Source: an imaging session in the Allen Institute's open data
# Inhibitory activity in visual cortex dips when a running mouse stops to answer

This mouse ran for almost the whole hour of its task, and it answered with its feet before it answered with its tongue. When the picture in front of it changed, it braked to a standstill and only then licked for water. The inhibitory neurons of its primary visual cortex went through two opposite states in that time. First they gave twice their usual response to the picture, whether or not the mouse went on to act. Then, if it did act, most of them dropped below their ongoing level and responded weakly to the next flash. Brief halts outside the task brought no such drop, although long unprompted stops brought about half of it.

A slower change ran underneath. A third of the cells climbed in activity whenever the screen stayed blank, and this climb at least doubled during the first 40 minutes of the task.

## The circuit and the experiment

Cortical inhibition comes from several families of cells. Parvalbumin cells restrain the cell bodies of excitatory neurons, and somatostatin cells restrain their dendrites. VIP cells, common in the upper layers, mainly inhibit somatostatin cells. Layer 1 has interneurons of its own, lying among axons from distant brain areas. In this four-month-old male, inhibitory cells of all families carried the calcium indicator jGCaMP8s. The recording therefore samples inhibition as a whole, and any family named below is an inference.

The 612 cells lay in a column 400 µm wide, at eight depths from 43 to 311 µm, running from layer 1 to about the top of layer 4. Each was imaged 9.5 times a second. Activity is given as a percentage of a cell's average brightness over the surrounding five minutes, and ± marks a standard error across trials.

One of eight natural pictures flashed for a quarter of a second every 0.75 s, with grey in between. It repeated several times and then changed, and a lick within 0.75 s of the change earned water. Occasionally a repeat was left out. Five minutes of grey screen came before and after the task, and a film closed the session. In this protocol, this is the stage at which a trained mouse meets a new set of pictures, although whether this was its first day with them is not known.

The mouse ran for 93% of the task, at a median of 31 cm/s, easing off by about a quarter around each flash. For 53 minutes it worked, catching 116 of 193 changes (60%) and licking at 12% of repeats. It noticed more than that score suggests. It began braking hard about 0.15 s after a change and halted on 80% of those it met while running, whereas its rewarded licks came at a median of 0.57 s. Of its 77 misses, 45 were simply late licks. For the last seven minutes it kept running but earned nothing.

## Acting on a picture

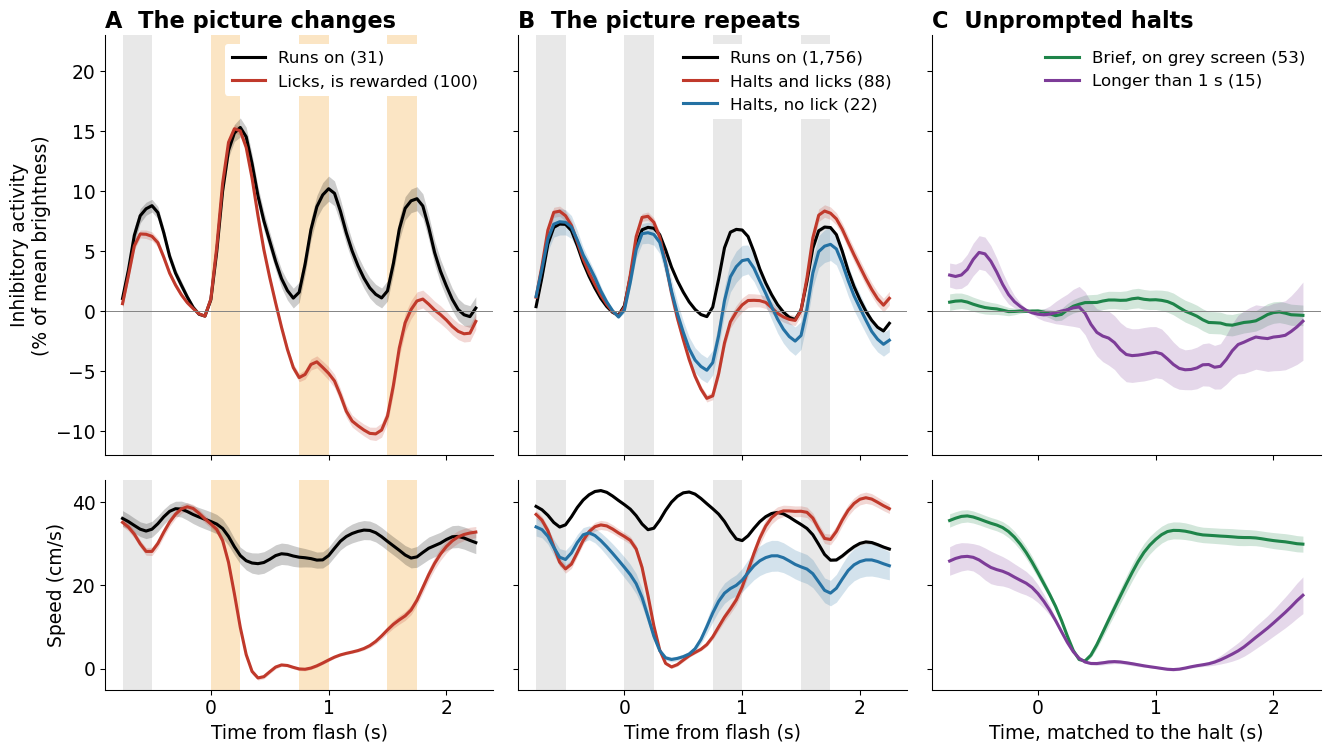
**1. Most inhibitory cells dip when the mouse halts in answer to a flash.** The figure shows average activity above and running speed below, with flashes shaded and trial counts in brackets. After a rewarded change, activity sank to 9.7 ± 0.5% below its starting level at about 1.4 s. That fall is larger than the rise an ordinary flash produces. Of all cells, 73% fell reliably and 3% rose. The dip was shallowest in layer 1 (3.9%) and deepest at 311 µm (14.2%).

The dip was not exhaustion after a large response. On 31 changes that the mouse ran through, most of them late in the session, the first response was just as large, and activity at 1.4 s was slightly above baseline (1.4 ± 0.8%).

Nor did the dip need a new picture, water or a lick. When the mouse halted and licked at a mere repeat, activity was down by 6.5 ± 0.3% at 0.6–0.7 s. On 22 occasions it halted without a recorded lick, and activity still fell by 4.6 ± 1.0%. The dip emerged at about 0.4 s, after braking had begun, and it came no later on trials with slow licks than on trials with fast ones.

The obvious explanation is that running excites these cells and stopping withdraws the excitation. Locomotion is known to raise the activity of all three main interneuron families during visual stimulation (eLife 2016, PMC5030095). But 53 brief halts on the grey screen, resembling those made at repeats, left activity unchanged at the matching moment (+0.9 ± 0.7%). So did 33 halts during the film (−0.9 ± 1.3%), when the cells had plenty of visual drive. These halts were somewhat gentler and mostly came late in the session, yet even the most abrupt of them produced no dip. This also argues against a simple jolt of the brain under the microscope.

A rewarded stop, however, lasted about 1.3 s, and standing that long lowered activity even without an answer. The mouse made 15 unprompted stops of more than a second, on the grey screen, during the film or after it had given up working. Activity was then down by 4.7 ± 1.7% at 1.4 s, again most in the deepest cells.

Loss of running may thus explain about half of the dip during reward, while the quick dip at even a brief halt seems tied to answering a flash. Its cause is a guess. Inhibitory firing in visual cortex is tightly coupled to local excitation (eLife 2020, PMC7324160), so a fall this widespread probably means that the whole local circuit has lost drive, rather than that excitatory cells have been set free. Frontal axons in visual cortex carry activity related to licking (Cell Reports 2022, PMC9247711) and are one possible route. A squint or eye movement that accompanies the response could also contribute. No eye or pupil record was available to test that.

**2. During reward, the next picture is only weakly represented.** When the mouse ran through a change, the following flash lifted the population by 7.0%. When it was collecting water, that flash made only a small bump on a falling trace. The part of the response that distinguishes one picture from another was about half as large. The population identified the picture on 67% of these flashes, against 95% after changes the mouse ran through. One flash later, accuracy was back at 95%.

The picture's signal was therefore weakened but not cut off, and the eyes cannot have been shut throughout. After a brief unrewarded lick at a repeat, when the mouse was already speeding up again, the next flash produced a normal rise (6.4%, against 5.9%), although accuracy slipped to 81%. The low state seems to last as long as the mouse stays stopped. On 21 rewarded trials when it was still standing two flashes after the change, accuracy had recovered only to 81%, against 98% when it had moved off. A flash that lands inside a stop probably finds the circuit at low gain. Some of the apparent loss may be the previous response fading beneath the new one.

## What the cells report about the pictures

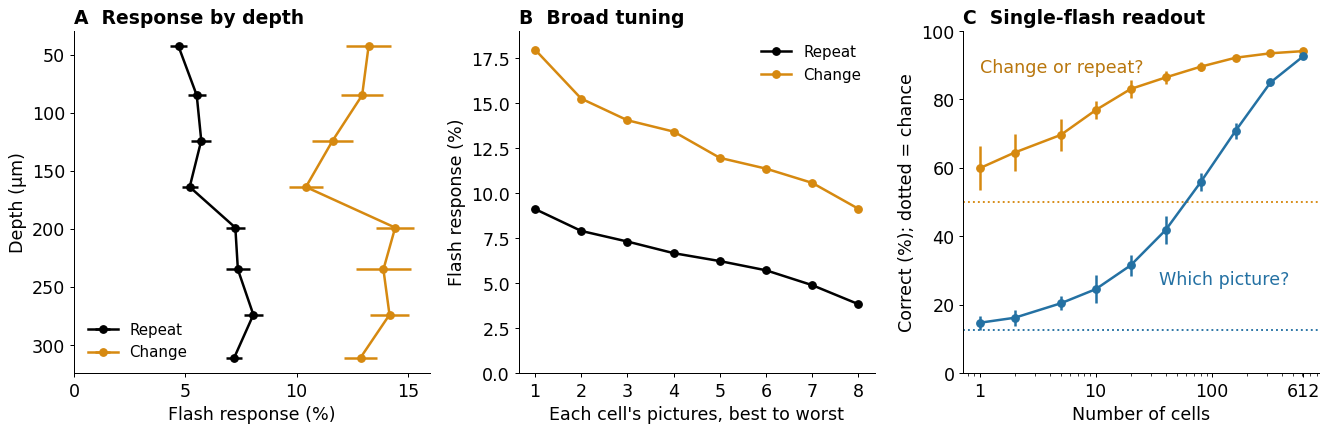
**3. A change doubles the response, whatever the mouse does about it.** Flash responses were fast, reaching half their height in about 70 ms. A repeat raised activity by 6.3% and a change by 12.8%. Changes were reliably stronger in 80% of cells and weaker in 1%. The contrast was greatest in layer 1, where a change gave 2.8 times the repeat response, and it declined to 1.8 times at the two deepest levels. Layer 1 cells stood out mainly because they answered repeats weakly.

The size of this signal said little about the behaviour. It measured 13.0 ± 0.3% on hits and 12.5 ± 0.5% on misses, most of which were late licks. It was still 13.6 ± 0.7% in the final minutes, when the mouse let 42 changes in a row go unrewarded. Conversely, mistaken licks at repeats followed responses only slightly larger than usual (6.8% against 6.2%), and just 2% of those responses resembled a change. The mouse's errors probably arose beyond these cells.

The extra response faded quickly with repetition. With the mouse running steadily, the first three flashes of a picture gave 2.0, 1.3 and 1.2 times the settled response. Whether the previous change had been rewarded made no difference. A short rest restored only a little. After an omitted flash, the same old picture evoked 9.3%, but much of that gain arose because activity was already climbing when the picture returned. Allowing for this, the response recovered about a fifth of the way to that of a change. The mouse nevertheless licked at 42% of those returning pictures, although it licked at only 1% of the omissions themselves.

A likely mechanism is adaptation in picture-specific inputs, which weaken with use and recover slowly with rest. A new picture would arrive through fresh inputs, and a repeated one through inputs that a single pause only partly restores. A surprise signal from other areas could also contribute.

**4. A few cells show that something changed, but it takes hundreds to show what.** Activity rose at a flash in 96% of cells. Some of that is glow from surrounding axons and dendrites, and the share was 78% under a stricter allowance for it. Some cells also climb when no flash comes, and 72% rose reliably more at a flash than at its omission. Tuning was broad. On average a cell's best picture evoked 9.1% and its worst still evoked 3.8%. Although 85% of cells had a reliable preference, picture identity accounted for only about 2% of the typical cell's flash-to-flash variation.

Twenty randomly chosen cells were enough to tell a change from a repeat with 83% accuracy, on single flashes not used to train the readout (chance 50%). The same number named the picture only about 32% of the time (chance 12.5%). Naming it reached 71% with 160 cells and 93% with all 612. Both readouts fell to near chance when the stimulus record was shifted in time.

Parvalbumin cells are known to be broadly tuned while keeping individual biases, and to inhibit most strongly the excitatory cells that share those biases (Neuron, PMC7618320). Pooling of this kind would produce what is seen here. Most cells would inherit the shared surge at a change, and each would keep a faint trace of which excitatory neighbours were active.

## When the screen stays blank

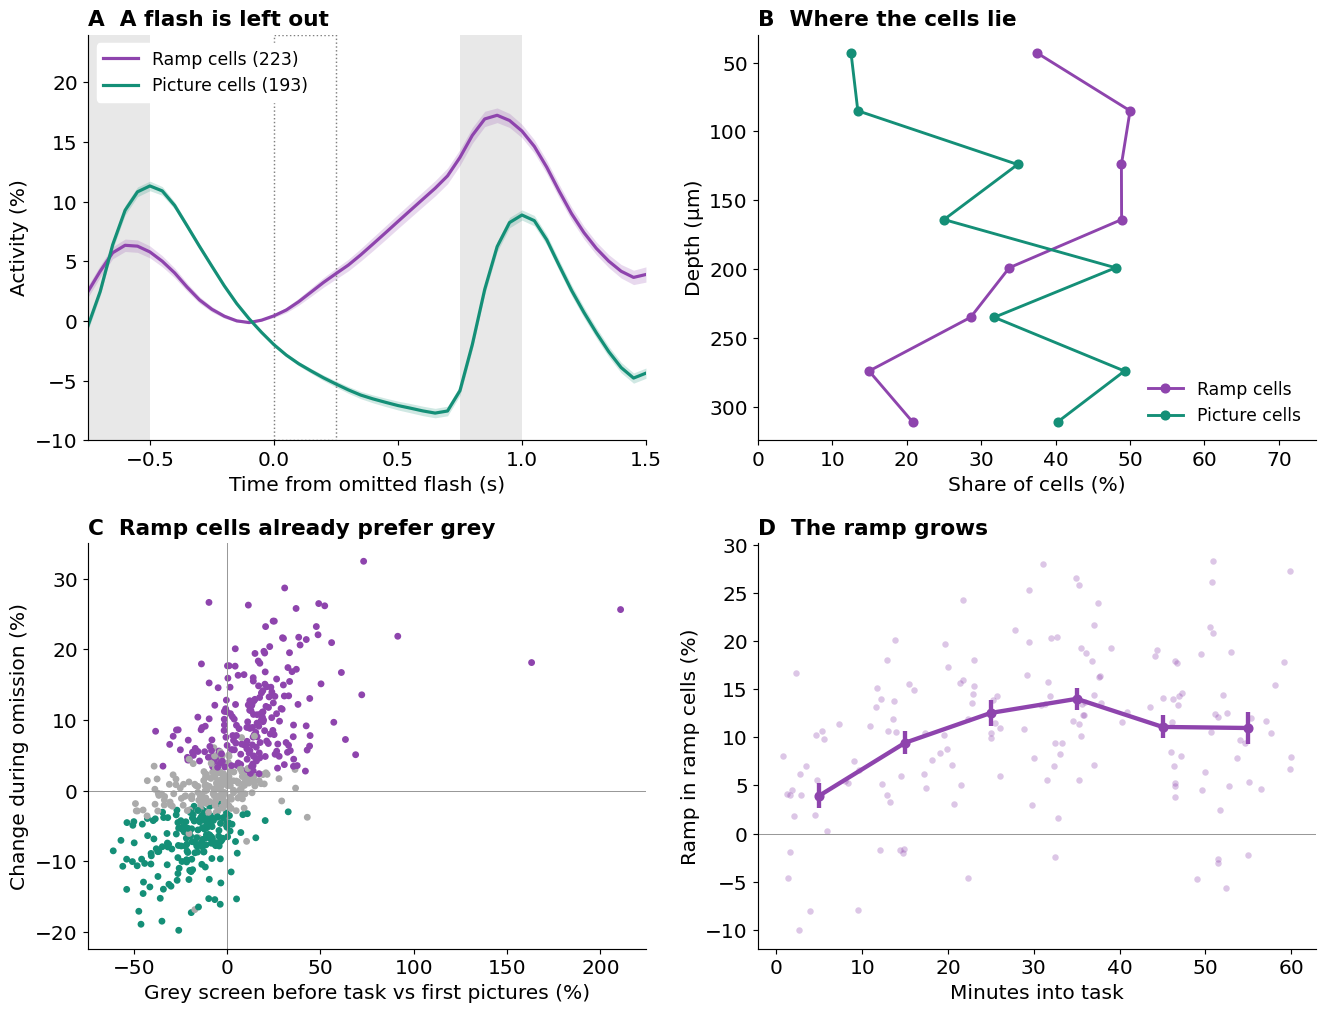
**5. The cells that climb during an omission are cells that prefer a blank screen.** Omitted flashes spread the population along a continuum. In 223 cells at one end (36%), here called ramp cells, activity rose steadily through the gap, by 10.5% on average. In 193 cells at the other (32%), here called picture cells, it sank by 7.3%. Each cell's behaviour was highly repeatable between separate sets of omissions (correlation across cells 0.95). Ramp cells made up 49% of the cells at 85–164 µm but only 18% at 274–311 µm, where picture cells made up 44%.

A rise during an omission invites the idea that the cells signal a broken expectation. Three observations favour something simpler. First, the rise began about 0.1 s before the missing flash was due and continued smoothly through that moment. Electrical recordings in this task show the same uninterrupted ramp (Science Advances 2025, PMC12094227).

Second, the difference was visible as soon as the task began. Ramp cells were typically 14% brighter on the opening grey screen than during the first two minutes of pictures, whereas picture cells were 17% dimmer. This preference predicted each cell's behaviour during omissions (rank correlation 0.68). The mouse slowed when the task started, but the relation was just as strong at the end of the task (0.75), when its speed hardly changed.

Third, the film, which has no blanks, lowered ramp cells by 30% relative to the grey screen and raised picture cells by 16%, again at similar running speeds.

Ramp cells thus seem to be held down by sustained visual stimulation and to recover whenever it pauses. Most still gave a small, brief response to each flash, less than half that of picture cells. Their depth and behaviour suggest that many are VIP cells. Those are known to be suppressed by high-contrast stimuli and to trade inhibition with somatostatin cells (eLife 2020, PMC7591255). The picture cells may be the parvalbumin and somatostatin side of that contest. The two groups were not opposed in everything. Both dipped during reward, ramp cells by 13% and picture cells by 6%.

**6. The ramp grows within a single session.** In the first ten minutes, ramp cells rose by only 3.9 ± 1.3% during an omission. By minutes 30–40 they rose by 14.0 ± 1.1%, and they then settled near 11%, staying there even after the mouse stopped working. The ramp grew in 95% of these cells. Over the same 40 minutes their flash response shrank from 4.7% to 3.7%, while that of picture cells hardly moved (9.3% to 9.0%).

Behaviour may exaggerate this growth, because the mouse ran more slowly at first and early omissions that fell near a lick showed almost no ramp. Among omissions with similar running speed and no licking, the ramp still doubled, from 7.4% in the first quarter of an hour to 14.2% in minutes 25–40. Part of the growth was shared across the population, since picture cells also sank less as time went on (9.7% early, 6.0% later). The size of a ramp did not reliably predict whether the mouse licked at the next picture.

Comparisons between sessions have shown that VIP cells are driven by novel pictures and show little omission activity with them, but ramp strongly once pictures are familiar (eLife 2020, PMC7043888). Electrical recordings of mixed cell types, though, found steeper ramps with novel pictures (PMC12094227). If the ramp cells are VIP cells and the pictures were new, part of the shift towards ramping may happen in about half an hour. One possible mechanism is that novelty-related drive fades while picture-evoked inhibition of the ramp cells strengthens, leaving more to rebound from. However, familiarity and elapsed time advanced together here. A slow change in arousal could give the same curve.

## A late change in the tissue

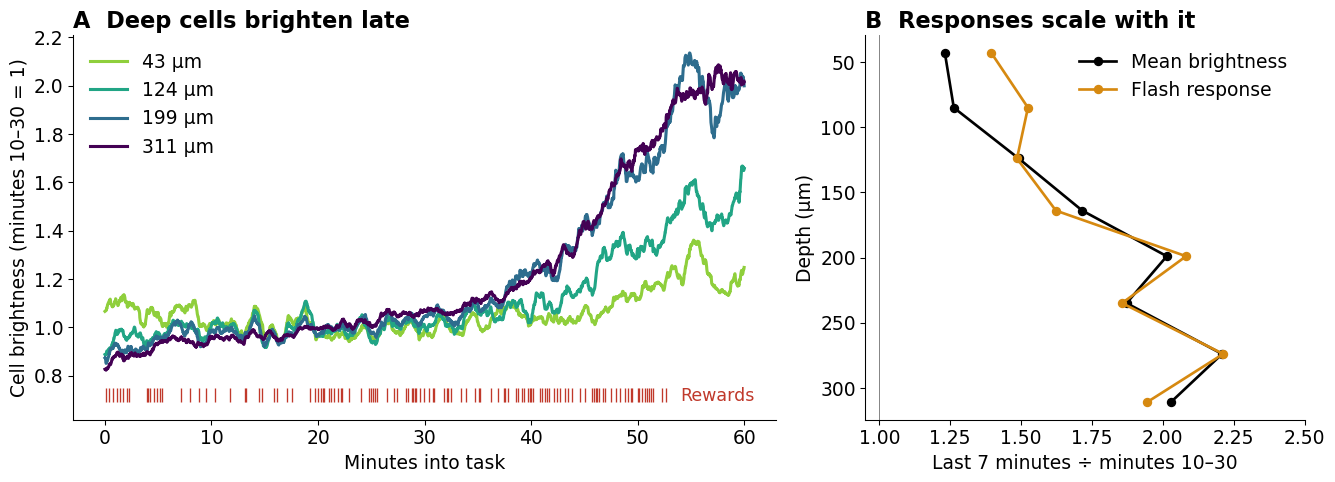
**7. Deep cells doubled in brightness, probably without doubling their firing.** From about minute 35, fluorescence began to climb. In the last seven minutes of the task, the typical cell at 199 µm or deeper was twice as bright as in minutes 10–30, and 98% of those cells had brightened. Layer 1 cells gained only about a fifth. The climb levelled off at about the time the mouse stopped working.

It would be easy to read this as inhibition building up until the animal quits. The evidence points elsewhere. Flash responses in deep cells grew by the same factor as their brightness (2.0 against 2.1), leaving the proportional response unchanged. Ramp cells and picture cells at the same depth brightened about equally, and the surrounding tissue brightened too. The gain was patchy, between 1.3 and 2.9 times in most deep cells, and cells lying above one another tended to brighten alike. The focal plane moved by no more than about 5 µm, and the mouse ran no faster.

A multiplier that increases with depth is what clearer tissue would produce, because light to and from deep cells has the most tissue to cross. The mouse had received 0.84 ml of water by the time it quit. One guess is that rehydration both altered light scattering in the cortex and ended its thirst. Nothing here tests that, and a real rise in cellular calcium cannot be excluded. The dip after halts and the growth of the ramp were both established before the brightening took off.

## What this session adds

The change response and the existence of ramping interneurons agree with earlier work. The less expected results are that inhibitory cells dip after even a brief halt made in answer to a flash, whereas halts outside the task lowered them only when prolonged, and that the ramp builds up over tens of minutes. Both come from one mouse that almost never stood still, with neither its excitatory cells nor its eyes observed. In this animal, the inhibitory population reported the picture and its recent history for the first third of a second after a flash. For the second that followed, its activity depended heavily on what the mouse did about it.

